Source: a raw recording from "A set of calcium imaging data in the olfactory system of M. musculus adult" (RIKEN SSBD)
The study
The authors use in vivo two-photon GCaMP imaging in adult mice to record sensory neurons, their axon terminals in glomeruli, and mitral/tufted cells, comparing activity during nasal airflow (natural breathing, artificial sniffing or continuous flow) and during odors at several dilutions.

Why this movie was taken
It is one recording of a collection comparing airflow patterns and odor dilutions; it was not chosen for what it shows. It films olfactory bulb mitral/tufted cells (dendrites in glomeruli, inferred; GCaMP variant unknown) with valeraldehyde 1:1000 and periodic airflow, one artificial sniff per 0.6 s (labels inferred). A matching recording uses continuous airflow. Both panels show the same 509 x 24 µm strip. Top: gray fluorescence, fixed contrast. Bottom: dF/F against the 41-46 s mean, 4 µm blur (black no change, red +30%, yellow +80%, white +150% or more, blue -25%, cyan -50%). 188 frames, 0.106 s apart, each the mean of 3 scans, cover 41.0-60.8 s of 315 s. The first of six odor presentations starts at about 48 s (inferred, not recorded); its end is not given. There is no motion or bleaching correction, and detector offset is not subtracted.

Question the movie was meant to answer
Does fluorescence along the strip change with the sniff cycle or around the odor presentation, and if so where, when and in which direction?

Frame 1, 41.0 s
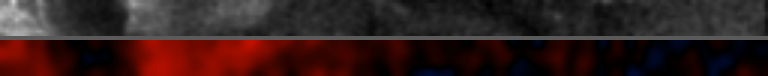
Mitral and tufted cells, the output neurons of the olfactory bulb, each send an apical dendrite into a glomerulus, where it branches into a tuft. There, sensory axons that generally share one odorant receptor release glutamate onto it, while periglomerular and short-axon cells shape the response through inhibition. Spiking and synaptic input let calcium into the tuft, and GCaMP reports that calcium with a lag. Sensory axons in about half of glomeruli also respond to airflow itself, and mitral dendrites in about 80% do (reviewed in PMC13116878), so each 0.6 s artificial sniff may drive the tufts before any odor arrives. Valeraldehyde will test whether odor adds to, replaces or suppresses that rhythm.

The odor is still about 7 s away, yet the tufts are not equally quiet. Neuropil roughly 100 µm wide, about the size of one glomerulus, sits around 20% above its own 41-46 s mean, and the smaller, brightest patch at the end of the strip about 15% above. The dark gap between them, probably a vessel or sparsely labelled tissue, stays near baseline, and the dimmer neuropil beyond shows only weak, patchy deviations. This probably catches a sniff-driven or spontaneous calcium rise in particular glomeruli. One frame cannot separate these, or exclude a slow drift or tissue movement, until the signal falls and perhaps recurs.

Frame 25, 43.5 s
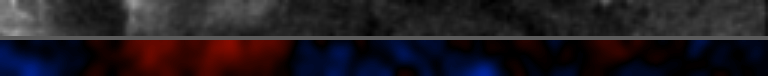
The tufts are cycling with airflow before odor arrives, which fits the sniff-driven explanation and rules out slow drift. In the roughly 100 µm neuropil beside the dark gap, GCaMP falls from about 20% above its mean to about 20% below it by 41.4 s, then peaks again near 41.6, 42.3, 42.8 and 43.4 s with a trough between each pair. By 43.5 s it is already falling. That is one rise and fall per 0.6 s, the inferred sniff period. Because the reference averages over sniffs, the dips are probably calcium clearing between inputs, rather than inhibition below rest.

The bright end patch keeps different time: it peaks at 42.7 s, while its neighbour is only climbing back to its mean, and is below its mean at 43.5 s while its neighbour is still above. The dimmer far neuropil also rises weakly at 42.6-42.7 s. Glomeruli therefore seem to prefer different sniff phases, perhaps through differences in sensory drive, local inhibition or tufted versus mitral contribution. Landmarks stay in place, though rhythmic focus shifts remain possible.

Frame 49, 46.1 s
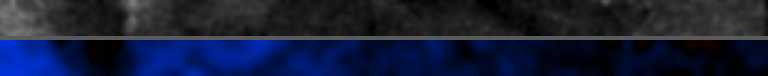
The tufts keep cycling with airflow, and each glomerulus holds its own place in the sniff. In the roughly 100 µm neuropil, GCaMP rises over about 0.25 s, peaks at 44.1 and 45.2 s about 20% above its mean, and declines over about 0.35 s to a trough just over 20% below it, as at 44.4 s. A brief burst of input followed by calcium clearance and indicator decay would give that moderately lopsided shape.

The end patch leads by roughly 0.1 s: it peaks at 45.7 s, when its neighbour is still low. Part of the dimmer neuropil peaks weakly with it, perhaps because those tufts receive earlier drive. In other recordings without odor, mitral and tufted cells also lock to different sniff phases (PMC7378796). Such offsets argue against uniform focus movement. At 46.1 s most tufts are below their means, probably a shared late-cycle trough rather than odor suppression, since odor is still about 2 s away.

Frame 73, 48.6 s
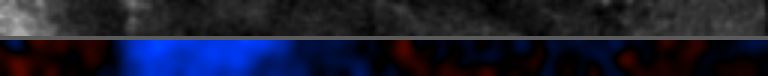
The mitral and tufted tufts are still following airflow, and the inferred odor onset at about 48 s has not visibly altered them. In the roughly 100 µm neuropil, GCaMP rises just under 20% above its mean at 46.4-46.5 s and falls to about 20% below it at 47.4 s. The swing after 48 s is almost the same, high at 48.2 s and low at 48.6 s. That low therefore looks like calcium cleared before the next input, rather than odor-evoked inhibition.

The end patch is back around or above its mean at 48.6 s while its neighbour is at its low, so its lead persists. Part of the dimmer neuropil rises weakly at 46.9 s, early in the cycle. Valeraldehyde may not have reached the epithelium yet, may drive these glomeruli only weakly, or may need several sniffs to act; the onset time itself is also only inferred.

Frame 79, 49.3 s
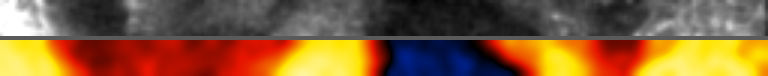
Valeraldehyde has probably reached the epithelium, and several glomeruli now respond far beyond the airflow rhythm. One more ordinary peak came first, in the roughly 100 µm neuropil at 48.8 s, and most tufts were low by 49.1 s. The end patch then climbs from about 20% below its mean to nearly 50% above it at 49.2 s, and to about 100% at 49.3 s. Neuropil beyond the 100 µm region and two far zones follow about one frame later, jumping from within 10% of baseline to about 70-100%. Such a steep, staggered onset fits one odor-laden sniff driving different receptor inputs.

The 100 µm neuropil responds too, though less obviously. Its trough is cut short at about 10% below its mean, and by 49.3 s it is over 20% above, when airflow alone should have left it low. Tufts between the activated zones stay about 5-10% below their mean, as they were from 48.9 s, while their neighbours rise. Lateral inhibition through short-axon and periglomerular cells is possible, but a prolonged trough is not excluded. Opposite signs with fixed landmarks argue against tissue movement. The roughly one-second delay suggests late odor arrival or an inexact inferred onset.

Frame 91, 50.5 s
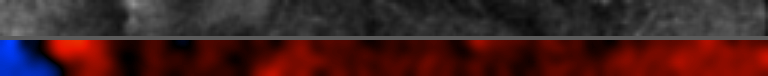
Valeraldehyde excites the tufts in two bursts about 0.6 s apart, then the glomerular pattern collapses within a few tenths of a second. The end patch peaks near 49.4 s and again at 49.9 s, and drops to about 20% above its mean between. The far zones exceed 150% at 49.4-49.6 s and again at 49.9-50.1 s, but keep over 90% between, so input or calcium clearance probably lasts longer there. The matching continuous-airflow recording also shows two bursts about 0.6 s apart before a collapse, so pulsed odor delivery, and not only the sniff, may set this timing, and odor offset is a likely cause of the collapse.

The 100 µm neuropil stays about 25-40% raised through 50.3 s, its usual deep troughs gone. The low tufts sink to about 14% below their mean on average, and over 20% in places. That is two to three times deeper than their ordinary trough and spans both sniffs, making real inhibition or lost drive likelier than a prolonged trough.

By 50.5 s those tufts are about 8% above their mean, close to their usual airflow peak and exactly when it was due. Airflow therefore appears to continue, although release from inhibition may contribute. The end patch instead sits 15-20% low where its next peak was due, which leaves post-excitatory inhibition or receptor adaptation as likely reasons.

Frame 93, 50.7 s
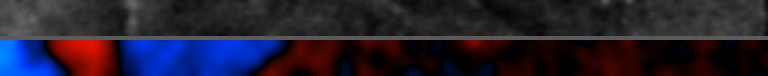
The glomerular tufts are losing calcium when airflow would normally refill them, so the drive behind the burst has failed or is being cancelled. In the roughly 100 µm neuropil, GCaMP falls from slightly above its mean at 50.5 s to nearly 20% below it at 50.7 s, although its next peak was due near 50.65 s. The end patch sinks further, to nearly 30% below its mean. Both therefore miss a beat, which fits post-odor inhibition or receptor adaptation. Absent airflow fits poorly, because the dimmer tufts beside them peaked on time at 50.5-50.65 s.

The far tufts settle from just under 20% raised to near their means, without this undershoot. The loss is thus concentrated in the glomeruli that cycled most strongly with airflow.

The dark tissue between the two depressed glomeruli stays about 20% raised, in places nearly 30%. Neither dark neighbour could scatter that light into it now, so calling it a vessel or unlabelled was probably too simple: it may hold sparse active processes, though its low fluorescence makes that uncertain.

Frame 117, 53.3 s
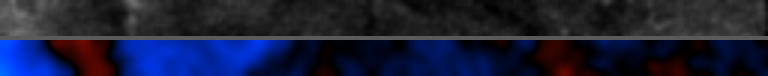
The two glomeruli that cycled most strongly with airflow are silenced for about a second, then rejoin the sniff rhythm in step, while their neighbours never stop. In the roughly 100 µm neuropil, GCaMP sinks to about 33% below its mean at 51.2 s, where a peak was due, and to about 42% below at 51.6 s. It then leaps to its mean by 51.8 s, falls to about 30% below at 52.2 s, and peaks 10% above at 52.4 s, on the beat projected from before odor. The first returning swing is already full-sized but starts from a lower floor, so fast input recovers before the slower depression has lifted.

The dimmer neuropil on the far side keeps peaking every 0.6 s, near 51.3, 51.7-51.9 and 52.4 s, and the tufts that odor had suppressed do so near 51.1, 51.7 and 52.3 s. Airflow therefore continued. The silence, about twice as deep as earlier troughs, must lie in the two glomeruli or their sensory input, as receptor adaptation or lasting inhibition would predict.

The end patch falls to about 37% below its mean at 51.4 s, recovers over successive beats and peaks near 53.0 s while its neighbour is below its mean, so its phase lead survives. Both are low at 53.3 s, as ordinary late-cycle clearance predicts. Most odor-excited far tufts stay near or about 5% below their means, but one small spot within them rises 30-40% at 51.4-51.6 s, a late, local calcium signal.

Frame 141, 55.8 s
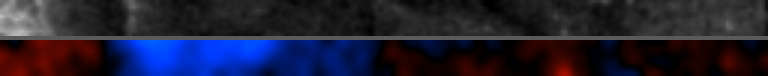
The sniff rhythm is fully re-established. In the roughly 100 µm neuropil, GCaMP is high at 53.6 s, about 22% below its mean at 54.6 s, then about 16% above at 55.4 s and 22% below again at 55.8 s. The 55.4 s peak falls five sniffs after the one at 52.4 s, and the swing of nearly 40% is close to its pre-odor size, so airflow drive and tuft excitability have largely recovered.

The end patch still leads: it is raised about 17% at 54.1 s while its neighbour is just above its mean, and is already up at 55.8 s while its neighbour is low. Part of the dimmer neuropil rises weakly with it. The far tufts show no renewed bursts, so odor has probably cleared, though adaptation remains possible. One small spot within the formerly excited zone still climbs 10-20% above its pre-odor level on many cycles, so odor has left at least a local aftereffect.

The dark gap is only about 5-10% raised at 53.3 and 54.6 s, far below its level at 50.7 s, so most of that rise has decayed. Its edge beside the end patch now partly follows that glomerulus's phase, as scattered light or shared processes would.

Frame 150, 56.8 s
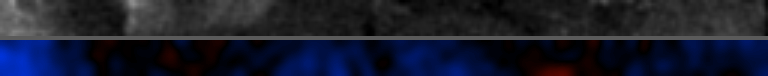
The tufts go through nearly two ordinary sniff cycles, and their sequence shows that calcium enters somewhat faster than it clears. In the roughly 100 µm neuropil, GCaMP climbs from about 22% below its mean at 55.8 s to about 18% above it two frames later, then declines to about 10% below by 56.3 s. It repeats this from a low at 56.4-56.5 s to a peak at 56.6-56.7 s, and is back near its mean at 56.8 s.

The end patch again leads: it is up at 56.5 s while its neighbour is low, and back at its mean by 56.7 s. Much of the dimmer neuropil weakly shares this early phase. The side of the dark gap facing the end patch follows it too, so that part of its signal may come from the glomerulus's processes or scattered light.

One small far spot stays slightly raised and is strongest when the 100 µm neuropil is low. Because that place showed no such rhythm before odor, a lingering local response is likelier than focus drift.

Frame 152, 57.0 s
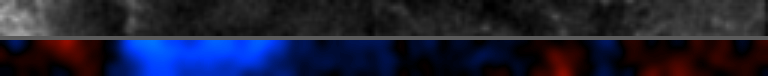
The two airflow-driven glomeruli are at opposite points of the same sniff: one is still clearing calcium as the other takes up the next input. In the roughly 100 µm neuropil, GCaMP falls from near its mean at 56.8 s to about 16% below it at 56.9 s and about 24% below at 57.0 s. The end patch, still more than 20% low at 56.9 s, climbs to around or slightly above its mean one frame later, roughly one cycle after its last rise. The far tufts rise weakly with it, suggesting they share its earlier drive.

The dark gap is raised mainly on the side facing the end patch, which favours that glomerulus's processes or scattered light as its source.

This ordinary trough reaches only a little over half the 42% floor of the silenced period. Calcium therefore does not clear fully between sniffs, and the silence removed drive that normally persists through the trough. The small far spot is again raised, about 13%.

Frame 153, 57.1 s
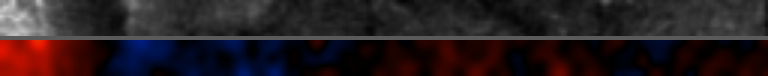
The next sniff's input has now reached both airflow-driven glomeruli, with the end patch still ahead. GCaMP in its tufts climbs from around its mean to about 23% above it in one frame, while the roughly 100 µm neuropil rises from about 24% below its mean to only about 4% below. That neuropil therefore recovers most of its trough within about 0.1 s, much as it did after 55.8 s, whereas the preceding fall took about 0.3 s: rapid calcium entry, then slower clearance and indicator decay.

The recovery spans the whole neuropil together, as expected if its tufts share one glomerular input. The dimmer neuropil beyond also moves from slightly low to near or just above its mean, so it probably shares this drive weakly. The far tufts, raised one frame earlier, do not rise further. Such staggering makes a uniform focus shift an unlikely explanation.

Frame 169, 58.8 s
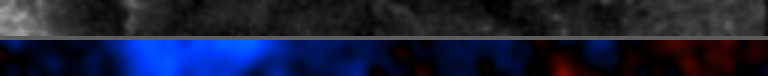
The tufts run through almost three more sniffs with the same relay: the end patch takes up calcium first, the roughly 100 µm neuropil follows, and nothing suggests new odor drive. GCaMP in that neuropil is 20-25% below its mean at 57.6 s and again at 58.8 s, two cycles later, and about 15% above it at 57.9 and 58.5 s. The end patch falls from about 23% above to nearly 20% below between 57.1 and 57.4 s, then is raised at 57.6 and 58.3 s while its neighbour is low.

The far tufts rise weakly at 57.6 and 58.8 s and dip at 57.4, 58.0 and 58.5 s. They therefore do follow airflow, on the earlier phase, perhaps with weaker receptor input.

These troughs stay at little more than half the depth of the silenced period's floor, so that silence still needs adaptation or inhibition, not merely an ordinary gap between inputs. The small far spot strengthens at 57.6 and 58.7 s, when the 100 µm neuropil is low, so it too follows the sniff, on a phase of its own.

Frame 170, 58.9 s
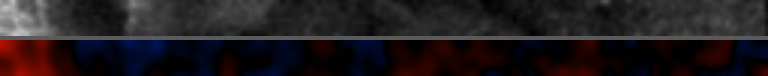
The next sniff drives calcium back into both airflow-driven glomeruli, closely repeating the step between 57.0 and 57.1 s, three cycles earlier. GCaMP in the roughly 100 µm neuropil climbs from about 24% below its mean to almost its mean in one frame. The end patch, just below its mean at 58.8 s, reaches about 14% above it, less than the 23% of that earlier sniff, but its lead persists. The neuropil rises together from edge to edge, again consistent with one shared glomerular input.

The dimmer neuropil moves from slightly low to near or just above its mean, consistent with weak shared drive. The far tufts stay weakly and patchily raised, with no odor-like burst.

The small far spot fades toward the level of its surroundings as the 100 µm neuropil refills, in keeping with its opposite phase.

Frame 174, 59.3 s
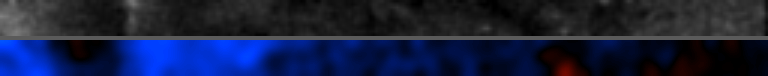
The two airflow-driven glomeruli complete a sniff response and then clear it, and the end patch's lead holds in both the rise and the fall. GCaMP in the end patch drops from about 14% above its mean at 58.9 s to about 7% below at 59.1 s, and sits just over 20% below by 59.2 s, with little change one frame later. The roughly 100 µm neuropil peaks at 59.0 s, about 18% above its mean, is still 10% raised at 59.1 s and reaches just over 20% below only at 59.3 s. This fall over about 0.3 s matches its earlier cycles and is what calcium clearance plus indicator decay would give once the input ends.

The far tufts dip weakly around 59.1-59.2 s and return toward their means by 59.3 s, probably as the next early-phase drive begins.

The small far spot is undetectable while the 100 µm neuropil is high and reappears in the same place by 59.2-59.3 s as that neuropil empties, so it behaves as one structure with its own late phase.

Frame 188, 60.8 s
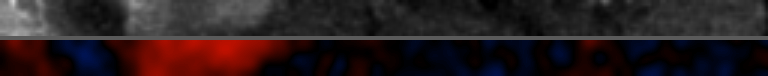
The tufts end the movie in their airflow rhythm, with no new odor burst. GCaMP in the roughly 100 µm neuropil is raised 13-17% at 59.7 and 60.3 s, about 26% below its mean at 60.6 s and 16% above it at 60.8 s, three cycles after the 59.0 s peak. The end patch still leads: it is raised at 60.1 s while its neighbour is low, and already near its mean at the 60.6 s trough. Different sensory drive or local inhibition could set that offset. Parts of the dimmer neuropil and far tufts rise weakly around 60.0-60.1 s, on the early phase.

The small far spot strengthens at 59.3, 59.9-60.1 and, faintly, 60.4-60.7 s, around the lows of the 100 µm neuropil, and fades at its highs. The tissue shows no sniff-locked sideways shift there, and this place had no such rhythm before odor, so late-phase activity left by the odor response is likelier than movement, although small focus changes cannot be excluded. The larger swings keep fixed borders, so calcium remains their likely source.

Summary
Mitral and tufted cells extend dendritic tufts into glomeruli, where sensory axons excite them and local interneurons shape their responses. GCaMP reports the resulting calcium with a lag. From 41.0 s, before odor, artificial sniffs drove two glomerular regions: the roughly 100 µm neuropil and the bright end patch, which led it by about 0.1 s. Calcium in the neuropil rose over about 0.25 s and cleared over about 0.35 s, swinging about 20% either side of its mean (about 15% in the end patch) every 0.60 s.

At 49.2-49.3 s, valeraldehyde probably reached the epithelium. The end patch and several weakly airflow-driven zones rose 70-100%, and the far zones passed 150% at 49.4-49.6 and 49.9-50.1 s. The 100 µm neuropil stayed 25-40% raised without its troughs, and tufts between the excited zones fell up to 14%. The burst collapsed by 50.5 s. The two airflow-driven glomeruli then missed about two beats, the neuropil falling 42% below its mean at 51.6 s, while neighbouring tufts kept cycling on time. The neuropil rejoined the beat at 51.8 s and regained its usual range over the next one to two seconds. The cycle continued to 60.8 s with the lead intact and no new burst.

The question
Yes, for both. Sniff-linked rises and falls are strongest in the 100 µm neuropil and end patch. They are about 5% or less in the dimmer tissue, where the unsubtracted detector offset makes changes look smaller. At 41.0 and 60.8 s the neuropil is high, at 55.8 s it is low while the end patch is up, and at 57.1 s the end patch leads its recovery. In the continuous-airflow recording this rhythm is absent and the same neuropil is much dimmer while its neighbours are not, so pulsed flow probably both modulates that glomerulus and lifts its mean. Around odor, 49.3 s shows the end patch and other zones strongly excited while tufts between them fall; from 50.7 to 51.6 s the two airflow-driven glomeruli are silenced. The continuous recording repeats this order: excitation in two bursts about 0.6 s apart, then depression of both glomeruli. Odor timing is inferred and this is one presentation, so attribution to valeraldehyde is likely but unproven, and odor pulsing may contribute to the burst timing.

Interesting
1. The end patch keeps its lead before and after odor. This could reflect earlier sensory drive, local inhibition or a different tufted/mitral mix; mitral and tufted cells are known to lock to different sniff phases (PMC7378796). I am confident of the offset, not its cause. Imaging axon terminals and tufts together, with recorded airflow and interneuron blockade, would test it.

2. Tufts between excited zones fall two to three times below their ordinary troughs during odor. Their rise at 50.5 s comes when an airflow peak was due and at its usual size, so it is not by itself a rebound, although a similar rise occurs under continuous airflow. Lateral inhibition through short-axon or periglomerular cells is plausible, and lost airflow drive may add to the fall. Repeats across dilutions, silencing those cells and imaging sensory terminals would separate these.

3. The far tufts follow airflow weakly yet respond most strongly to odor, whereas the airflow-driven glomeruli miss beats afterwards. Because neighbours kept cycling, and the same glomeruli are depressed under continuous flow, interrupted airflow is unlikely; receptor adaptation or glomerulus-specific inhibition is left. Imaging sensory terminals would separate these, and the other presentations and blank trials would test repeatability.

4. A small spot in the odor-excited zone rose again at 51.4-51.6 s and then stayed slightly raised, peaking at the 100 µm neuropil's troughs. That place had no such rhythm before odor. It may be a process left active by the response; sideways movement was not found, but focus was not controlled. The later presentations would show whether it recurs.

